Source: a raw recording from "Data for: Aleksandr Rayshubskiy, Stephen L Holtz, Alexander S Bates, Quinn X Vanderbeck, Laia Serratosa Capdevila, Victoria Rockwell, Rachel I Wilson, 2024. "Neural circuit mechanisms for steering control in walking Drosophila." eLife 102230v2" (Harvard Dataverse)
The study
The authors investigate how neural circuits control steering in walking Drosophila. This part of the deposit holds 177 two-photon trials of the central complex from four experimental and four control flies.

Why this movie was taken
It is one trial of that set, experimental fly 19, trial 21, not chosen for what it shows. Inferred from file labels: GCaMP6f in E-PG compass neurons and the ATP-gated channel P2X2 in P-EN1 neurons, with puffs (presumably ATP) meant to activate P-EN1; controls lack the P-EN1 driver. The fly is inferred to be tethered on a ball; walking is not shown. Top: green is channel 1 (inferred GCaMP6f), magenta the red detector (source unknown). Bottom: green dF/F of the same field, black-red-yellow-white for 0 to 2.2, relative to each pixel's 20th percentile. Inferred puffs: 9.9, 28.0, 37.0 and 51.3 s; dose and site unrecorded. 250 frames, 0.2421 s each, 0 to 60.5 s. Each frame averages 3 volumes of 16 planes, so depths overlap. Smoothed, no motion correction: brain movement can also change dF/F. The neuropil is not named (possibly ellipsoid body, oblique); orientation and scale unknown.

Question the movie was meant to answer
Does the green signal change over the trial, where, and is any change related in time to the puffs?

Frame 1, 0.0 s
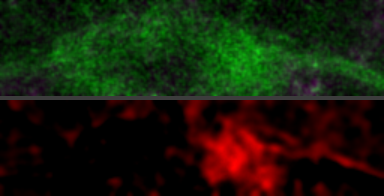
E-PG neurons form the fly's compass: in other work, each one arborises in one wedge of the ellipsoid body and sends axon branches to the protocerebral bridge and to the gall, a lateral neuropil (PMC5440168), and recurrent excitation with broad inhibition confines activity to a single bump that tracks heading. P-EN1 neurons carry turning signals and excite E-PGs at a shifted position, so they can push the bump around the ring as the fly turns. Here P-EN1 cells are thought to carry P2X2, a cation channel fly neurons normally lack, so puffed ATP should depolarise them, and GCaMP6f in E-PGs would then report whether the compass is driven to a new position.

Before any puff, the E-PG population is already unevenly active. Calcium is raised above its own low level in one lobe of the neuropil and up its flank, while the opposite lobe contains GCaMP but sits near baseline. That fits a standing bump, though one frame cannot show that it is a bump rather than slow drift or brain movement. The neurite bundle leaving this side probably holds E-PG axons, but its thin bright line is unreliable here because the brain sits slightly off its usual position. If the compass is working, this peak should persist or shift with turning, which is not shown here.

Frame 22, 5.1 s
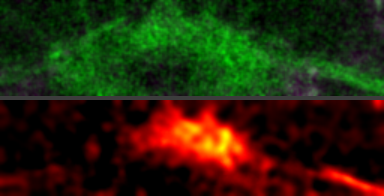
The E-PG population redistributes its activity within seconds, before any puff, so this movement comes from the fly's own circuit. Calcium in the lobe nearest the bundle fades by 1.7 s and surges at 2.4 s. Activity then lies over that flank and the crown of the arch at 2.9 to 3.2 s, low in the opposite lobe at 3.4 s as a weak patch, and back in the first lobe from 3.6 s, peaking at 4.6 s. By 5.1 s it has again left that lobe for the adjoining crown.

Lobe, crown, far lobe, lobe is what one quick lap of the ring would look like: E-PGs ahead are excited while inhibition silences those behind. Turning probably drives it, but walking is not shown. The brain jerks at 2.9 to 3.2 s and more weakly at 4.9 to 5.1 s, but it is in place at 2.4, 3.4 and 4.6 s, so motion is a poor explanation for the change of position.

The bundle contains two strands. One brightens with the near lobe at 2.4 and 4.6 s and is dim at 3.4 s, when the other is brighter. They probably carry neurites of different wedges.

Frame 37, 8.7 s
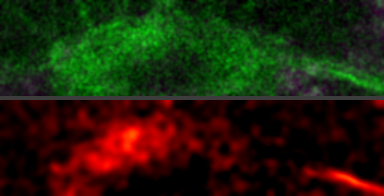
The compass bump holds its place for about three seconds, then moves on around the arch, still before the first puff, so the fly's own circuit is moving it. From 5.1 to 8.3 s, E-PG calcium stays in one broad patch over the crown and the flank nearest the bundle, as expected if recurrent excitation sustains those wedges while inhibition quiets the rest. By 8.7 s the near flank is close to baseline, the crown is down by about a third to a half, and a weaker, more spread patch occupies the flank and lobe farther from the bundle, continuing the direction seen earlier.

A quick turn, relayed by P-EN1 input, probably drove this, but walking is not shown. Crown and far flank are about equally active at 8.7 s, an intermediate position that favours a fast sweep over a jump. The lower calcium may mean GCaMP6f is still rising in newly recruited cells.

The brain shifts by about a tenth of the field height around 6.5 to 6.8 s, so the split patch and bright bundle then are probably partly motion. It is back close to place by 7.5 s and again at 8.5 s, so motion does not explain the later move.

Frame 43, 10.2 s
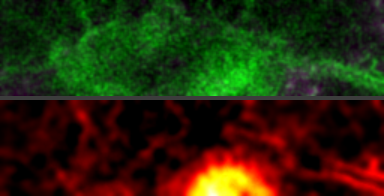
The bump carries on into the lobe farther from the bundle, then activity passes to the opposite lobe just as the first puff is thought to arrive. Calcium in the far flank and lobe climbs to a peak at 9.2 to 9.5 s, supporting the idea that newly recruited E-PGs were still filling with calcium at 8.7 s. That lobe is already fading at 9.7 s, before the inferred 9.9 s puff. The near lobe first gains clearly at 10.0 s, when both lobes are moderately active, and by 10.2 s it is the strongly active one, with weaker activity across the gap between the lobes and in a thin looped neurite at the bundle's outer end.

The departure from the far lobe began too early to credit the puff, but the near-side surge starts with it, so activated P-EN1 cells may have driven that part. The crown stays quiet, so the bump either jumped or continued through the lower ring, mostly outside the field. The brain jerks at 9.2 to 9.7 s, but both lobes changing in opposite directions, and the surge after it has settled, argue against motion.

The bundle strand that was bright with the crown stays bright with the far lobe; the other lights up only at 10.2 s, with the near lobe.

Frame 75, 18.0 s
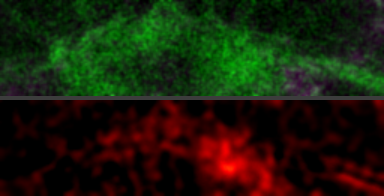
The E-PG bump builds along the lower ring and in the lobe nearest the bundle, climbs that flank, then fades. From 10.4 to 10.9 s calcium spreads across the gap between the lobes, and a thin looped neurite at the bundle's outer end lights up with it. The near lobe peaks by about 11.2 to 11.4 s, exceeding the display range, while the opposite lobe stays near baseline, as expected if broad inhibition lets one group of wedges win. After a dip at 12.1 s it surges again at 12.6 s and moves up the flank by 12.9 and 14.1 s. This favours a bump entering from the little-seen part of the ring over a jump.

The peak follows the inferred 9.9 s puff by about 1.4 s and is far stronger than any near-lobe activity before it, so P-EN1 drive probably contributed, though a turn cannot be excluded. The brain is nearly still from 10.2 to 12.9 s, so motion does not explain it. By 15.3 s activity is weak and diffuse; only a faint to moderate patch returns to that flank by 16.8 to 18.0 s. The bump has probably weakened, as reported when flies stop walking, or lies outside the field.

One bundle strand brightens and fades with the near lobe, so it probably carries those cells' axons; its neighbour does not follow.

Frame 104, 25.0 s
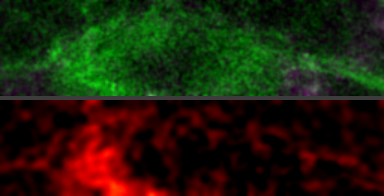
The E-PG compass shifts its activity several times in seven seconds, all between the first two inferred puffs, so the fly's own circuit is the likely driver. Calcium surges in the lobe nearest the bundle at 18.5 to 18.7 s and leaves it by 19.2 s, when the far lobe is active mostly at its cropped edge. It is back in the near lobe from 19.7 s and moves up that flank, peaking there at 21.1 and again at 22.6 s. By 23.8 s all visible wedges are near baseline, soon after a brief brain jerk at 23.3 s, and by 25.0 s the far lobe is active. Activity at the cropped edge suggests a bump passing through the unseen part of the ring, probably as the fly turns, though jumps between frames remain possible.

The 22.6 s surge, almost 13 s after the puff, shows that the near side can be active without P-EN1 drive. However, it sits farther up the flank and is weaker than the 11.4 s peak, and neither the gap nor the looped neurite lights up with it, so it does not reproduce what followed the puff.

The two bundle strands stay weak, apart from brief brightening of the near-lobe strand around 20.8 s.

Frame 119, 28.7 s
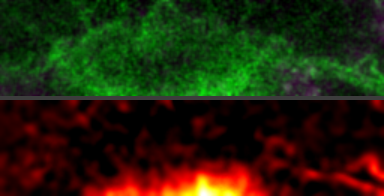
The E-PG bump holds in the far lobe for about three seconds, then leaves abruptly around the second inferred puff (28.0 s). Calcium in that lobe builds to 26.2 s, dips at 26.7 s, recovers by 27.5 s and is fading at 28.2 s, when faint activity appears low in the near lobe. By 28.4 s the far lobe is near baseline and the lower near lobe is strong; by 28.7 s a very strong patch lies along the cropped edge, spanning the gap between the lobes.

This is the second puff followed within a second by far-lobe loss and near-side gain, as expected if ATP-driven P-EN1 cells excite a new set of wedges. The unprompted 19 to 20 s handover had a similar order but was weaker and left the gap much quieter, so a turn is possible but a less complete match.

The gap and the looped neurite at the bundle's outer end brighten together, exactly as after the first puff. The brain moves very little, so these are probably calcium rises in lower-ring E-PGs and one of their axons, and motion is a poor explanation.

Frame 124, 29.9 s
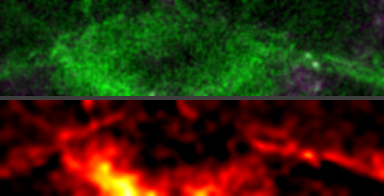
The E-PG bump gathers in the lobe nearest the bundle, then activity flips back to the far lobe in about half a second. At 28.7 s active wedges stretch along the cropped edge between the lobes. By 29.2 to 29.4 s the strongest activity is one compact patch in the lower near lobe while the far lobe is near baseline, as expected if recurrent excitation sharpens one group while inhibition silences the rest. That lobe weakens at 29.6 s, and by 29.9 s the far lobe dominates with the crown still quiet. The gap stays active through the flip, so the bump probably reversed through the lower ring, though a jump is possible.

The near-lobe peak comes about 1.3 s after the inferred puff, so P-EN1 drive probably contributed, but the position did not hold. The return could be the circuit correcting itself or a turn.

The brain slides slightly to a new resting position at 29.6 to 29.9 s, which brightens thin rims along both flanks and may alter the amplitudes, but hardly explains opposite changes in the two lobes.

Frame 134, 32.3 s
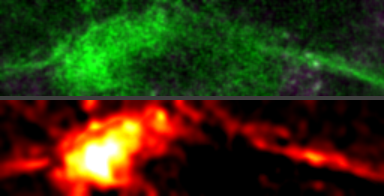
The E-PG bump settles in the far lobe for about a second and a half, then spreads up that flank toward the crown. By 30.4 s the near lobe is back at baseline while calcium in the far lobe exceeds the display range, as expected if recurrent excitation and broad inhibition leave one winning group. That group weakens through 31.8 s, losing its lower edge first. By 32.3 s the flank surges, with weaker activity reaching the crown, while the lobe itself stays strong, so new wedges are recruited ahead and only the lowest ones behind fall off.

Near lobe, lower ring, far lobe, then flank is one direction of travel, opposite to the early sweep. This supports a reversal through the lower ring over a jump, and probably reflects a turn the other way. At 2 to 4 s after the inferred puff, direct P-EN1 drive is uncertain.

The brain keeps its new position throughout, so motion is a poor explanation for the advance. That offset leaves thin bright lines along the bundle, so its glow says little about which cells are active.

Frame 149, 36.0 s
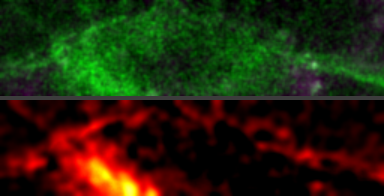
The E-PG bump fails to carry on over the crown. It falls back to the far lobe, holds there for about two and a half seconds, then slides toward the lower ring. By 33.0 s the flank and crown have faded; they partly recover at 34.0 to 34.7 s while the lobe stays most active, so the advance at 32.3 s was a brief widening rather than sustained travel. From 35.5 to 36.0 s the flank quiets and activity stretches along the cropped edge into the gap between lobes, a reversal that probably reflects a turn.

The near lobe stays near baseline throughout, consistent with one winning group under broad inhibition. This shift precedes the inferred 37.0 s puff and comes 8 s after the last, so direct P-EN1 activation is an unlikely cause.

A brief brain jerk at 32.6 to 32.8 s may shape the first fading, but the brain is steady from 33.3 to 36.0 s, so the later slide is probably real.

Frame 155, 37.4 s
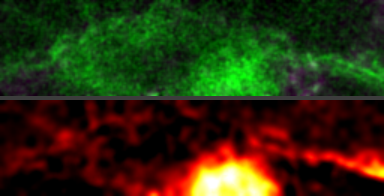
The E-PG compass abruptly hands its activity to the lobe nearest the bundle just after the third inferred puff (37.0 s). Before it, the bump is already sliding: calcium moves along the cropped edge from the far lobe into the gap, which is active by 36.4 s, and is weak by 36.9 s. At 37.2 s the far flank partly recovers while a broad second patch appears in the near lobe. By 37.4 s that patch exceeds the display range and the far lobe is near baseline, as expected if two groups compete and broad inhibition silences the loser. The gap joins the two patches at 37.2 s, so travel through the lower ring is as likely as a jump.

All three puffs have now been followed within about 1.5 s by a surge in the lower near lobe, with the gap and the looped neurite of the bundle active, a combination not reached at any unprompted handover so far. This strengthens the case that ATP-driven P-EN1 cells excite a fixed set of wedges. The slide already under way still allows a turn to contribute.

The near-lobe strand of the bundle brightens sharply, as expected for those cells' axons. The brain hardly moves, so motion is an unlikely cause.

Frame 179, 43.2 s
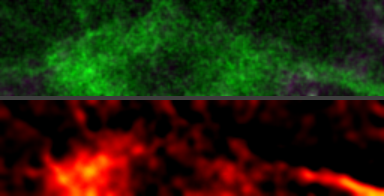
The E-PG bump stays mainly in the lobe nearest the bundle for about five seconds after the third inferred puff, then activity switches to the far lobe. Near-lobe calcium peaks at about 38.4 s. It is interrupted twice: at 39.6 s the far lobe briefly becomes the stronger of the two, and at 40.6 to 40.8 s both lobes are about equally active. In between it recovers fully by 40.3 s, and it dominates again to 42.5 s, farther up the flank. GCaMP6f decays faster than this, so these cells kept firing. Recurrent excitation may have held the position against a competing far group; lingering ATP on P-EN1 cells or a fairly steady heading could do the same. After the second puff, the near-lobe peak was lost within about a second, so any P-EN1 effect on how long the bump stays is inconsistent.

Both lobes are weak at 43.0 s, and by 43.2 s the near lobe is low and the far lobe moderately active, with the crown quiet. No puff is near, so a turn or internal correction is likelier, through the unseen lower ring or by a jump.

A brain jerk starts at 43.2 s and probably makes the bundle glow, so the switch rests on the lobes' opposite changes.

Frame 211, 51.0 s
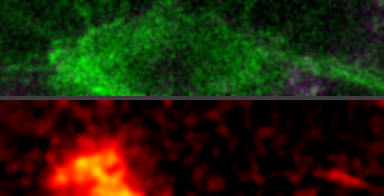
The E-PG bump stays on the far side of the arch for almost eight seconds, shifting between lobe and flank without crossing to the near lobe. Calcium is weak and spread toward the crown at 44.5 s, strong along the lobe and flank at 45.9 s, and reduced by 47.1 s to a moderate patch at the cropped edge. It rebuilds in the far lobe by 48.1 s and persists there, reaching up the flank at 50.2 s and leaning toward the gap between lobes by 51.0 s. Small turns probably shift it; the dips may be weaker firing or excursions into the unseen ring. Direct P-EN1 drive is unlikely 7 to 14 s after the last puff.

The near lobe and the looped neurite are quiet just before the inferred 51.3 s puff, so a surge there would be informative. However, each earlier puff also came when the bump was in or leaving the far lobe, so ordinary departure could mimic part of a puff effect.

The near-lobe strand of the bundle is silent throughout, as expected, while the other stays moderately active. The brain jerks until 44.1 s and briefly at 47.3 s, but is still from 48 s on.

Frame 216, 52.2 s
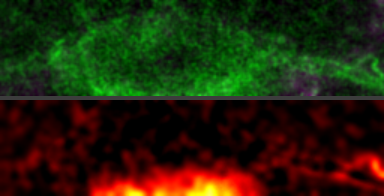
E-PG activity leaves the far lobe abruptly just after the fourth inferred puff (51.3 s) and reappears along the lower ring. Far-lobe calcium is strong at 51.3 s and spreads up the flank at 51.5 s, as a faint patch appears in the near lobe. By 51.8 s the far lobe has collapsed and the near lobe is moderately active. At 52.0 s the peak lies at the cropped edge between the far lobe and the gap; by 52.2 s activity spans the gap and the lower near lobe.

All four puffs have now been followed within about 1.5 s by the same pattern: the far lobe falls, the gap and lower near lobe surge, and the looped neurite at the bundle's outer end lights up. This strongly links it to P-EN1 drive onto a fixed set of wedges. The far group moved up the flank, away from the gap, before collapsing, and the near patch appeared while it was still strong, which favours competition and a jump, although a turn remains possible.

The brain stays still through the whole change, so the loop and the filled gap are activity and not displacement.

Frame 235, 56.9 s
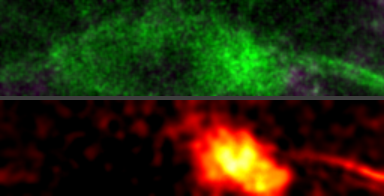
The E-PG bump gathers in the lower near lobe after the fourth inferred puff, loses that position, then regains the near lobe and climbs its flank. Activity that spanned the gap at 52.2 s is one strong near-lobe patch by 53.0 s, as expected if recurrent excitation and broad inhibition leave one winning group. At 53.5 s the lower far lobe takes over in a brief, strong patch; by 53.7 s both lobes are only moderately active, and at 54.4 s a dim far-lobe patch is what stands out. The near lobe is strong again at 55.4 s, weak at 56.4 s, and strong at 56.9 s, now farther up the flank.

The 53.0 s peak, 1.7 s after the puff, fits P-EN1 drive, but as after the second puff the position did not hold. The later return lacks the active gap and looped neurite that followed each puff, so it more likely reflects a turn or the circuit's own dynamics than lingering ATP.

The brain stays in place throughout, so the far-to-near alternation and the dips are unlikely to be motion.

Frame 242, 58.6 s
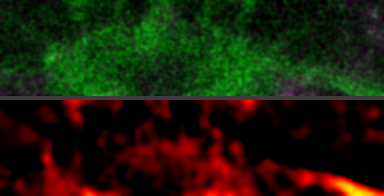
The E-PG bump holds in the lobe nearest the bundle for about a second, then collapses before any successor can be seen. Near-lobe calcium is highest at 57.1 s and still strong at 57.8 s, while weak activity reaches toward the crown, so E-PGs farther along the arch are faintly recruited but never take over. By 58.1 s the lobe has dropped by roughly a third, fast enough to suggest that these cells have nearly stopped firing and GCaMP6f is simply losing calcium. By 58.6 s only weak, scattered activity remains, with a little at the cropped edge of the far lobe. The bump has probably weakened or entered the unseen ring. More than six seconds after the last inferred puff, this is probably not direct P-EN1 drive.

The brain jerks at 58.3 to 58.6 s, so the bundle's apparent surge is probably neurites moving onto normally dark pixels, and the low activity at 58.6 s is not a reliable level. The brain was still in place at 58.1 s, so motion may deepen the collapse but does not explain its start.

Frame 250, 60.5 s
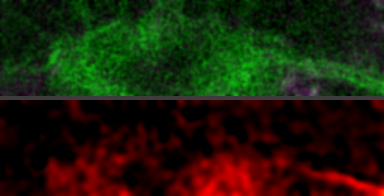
The E-PG bump briefly re-forms in the lobe nearest the bundle, then weakens again as the trial ends. The far lobe is moderately active at its cropped edge at 58.8 s and stronger at 59.0 s, so the collapse did have a successor. Both lobes are moderately active at 59.3 s. By 59.5 s the near lobe is strong and the far lobe near baseline, as expected if two groups compete and inhibition silences the loser, though averaging volumes could blend successive positions. The near lobe peaks at about 59.8 s and is weak by 60.3 s. The brain jerks at 60.0 to 60.3 s, but near-lobe calcium is still low at 60.5 s with the brain largely back, so motion alone is an unlikely cause.

This surge, about 8 s after the last inferred puff, shows that the near lobe can win without immediate P-EN1 drive. It lacks the strongly active gap and looped neurite that followed all four puffs, so the puffs seem to impose a pattern of their own, lower in the ring. Walking data would show whether the fly also turned.

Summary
E-PG neurons form the fly's compass: in other work, recurrent excitation and broad inhibition keep one bump of activity, which P-EN1 cells push around as the fly turns. Here E-PG calcium usually occupied one patch at a time, consistent with that design, and it moved readily without puffs. It began in the lobe nearest the bundle (0 s), probably made one quick lap (2.4 to 3.6 s), crossed the crown (5.1 to 8.3 s) and reached the far lobe by 9.2 s. Around the first inferred puff it moved to the lower ring and near lobe (10.2 to 14.1 s), then shifted repeatedly until 25 s. After the second puff it passed through the lower ring into the near lobe (28.4 to 29.4 s), but was back in the far lobe by 29.9 s and surged up that flank at 32.3 s. After the third it stayed mainly in the near lobe for about five seconds, with two interruptions (39.6, 40.6 s). The far side then dominated to 51.5 s. After the fourth puff, near-lobe peaks came and went, with brief far-lobe returns (53.5, 59.0 s), until both lobes were weak at 60.5 s.

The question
Yes. The green signal clearly changes, mainly as opposite gains and losses in the two lobes, with less in the crown (compare 18.0, 32.3 and 51.0 s). The change is also tied to the puffs. Within about 1.5 s of all four, the lower ring between the lobes, the lower near lobe and a looped neurite of the bundle lit up together (10.9, 28.9, 37.7, 52.2 s). The loop reached dF/F 1.3 to 1.7 after each puff and at most 0.75 at any other time. Unprompted near-lobe surges (2.4, 4.6, 20.8, 22.6, 59.8 s) did not reproduce this pattern. The brain moved little during these responses, so displacement is a poor explanation. In another trial of this fly, three puffs that found the bump in or near the far side were likewise followed by a near-lobe switch, though a fourth was not. In a second experimental fly most puffs lit one fixed lobe, while in a control fly the first four puffs left a standing bump unmoved. This supports P-EN1 drive of a fixed set of wedges. It is not complete proof: the far lobe was already fading before the first puff and the bump already sliding before the third, only one control trial was compared, and walking is not shown.

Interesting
Two separated patches coexist briefly during handovers (clearest at 10.0 and 51.5 s). This could mean that distant E-PG groups compete and the bump jumps. I am moderately unsure, because averaging volumes could blend successive positions and the lower ring is partly outside the field. Faster imaging of the whole ring would distinguish a jump from rapid travel.

The near-side position lasts four to five seconds after the first and third puffs, but is lost within one or two seconds after the second and fourth. Turning, visual input or the ATP dose might decide whether a forced position is kept or corrected. Confidence is low with four puffs; repeated fixed-dose puffs with tracked walking, in darkness and with a visual landmark, would test it.

The bundle's two strands report different wedges: one follows the lower near lobe closely, the other follows the crown more loosely. They are probably E-PG axons sorted by their place in the ring; tracing them to the bridge or gall would test this.

Both lobes sometimes fall quiet together (15.3, 23.8, 43.0 s). The bump may weaken, perhaps when the fly stops, or pass into the unseen ring. Motion-corrected imaging of the full ring with walking speed would separate these.

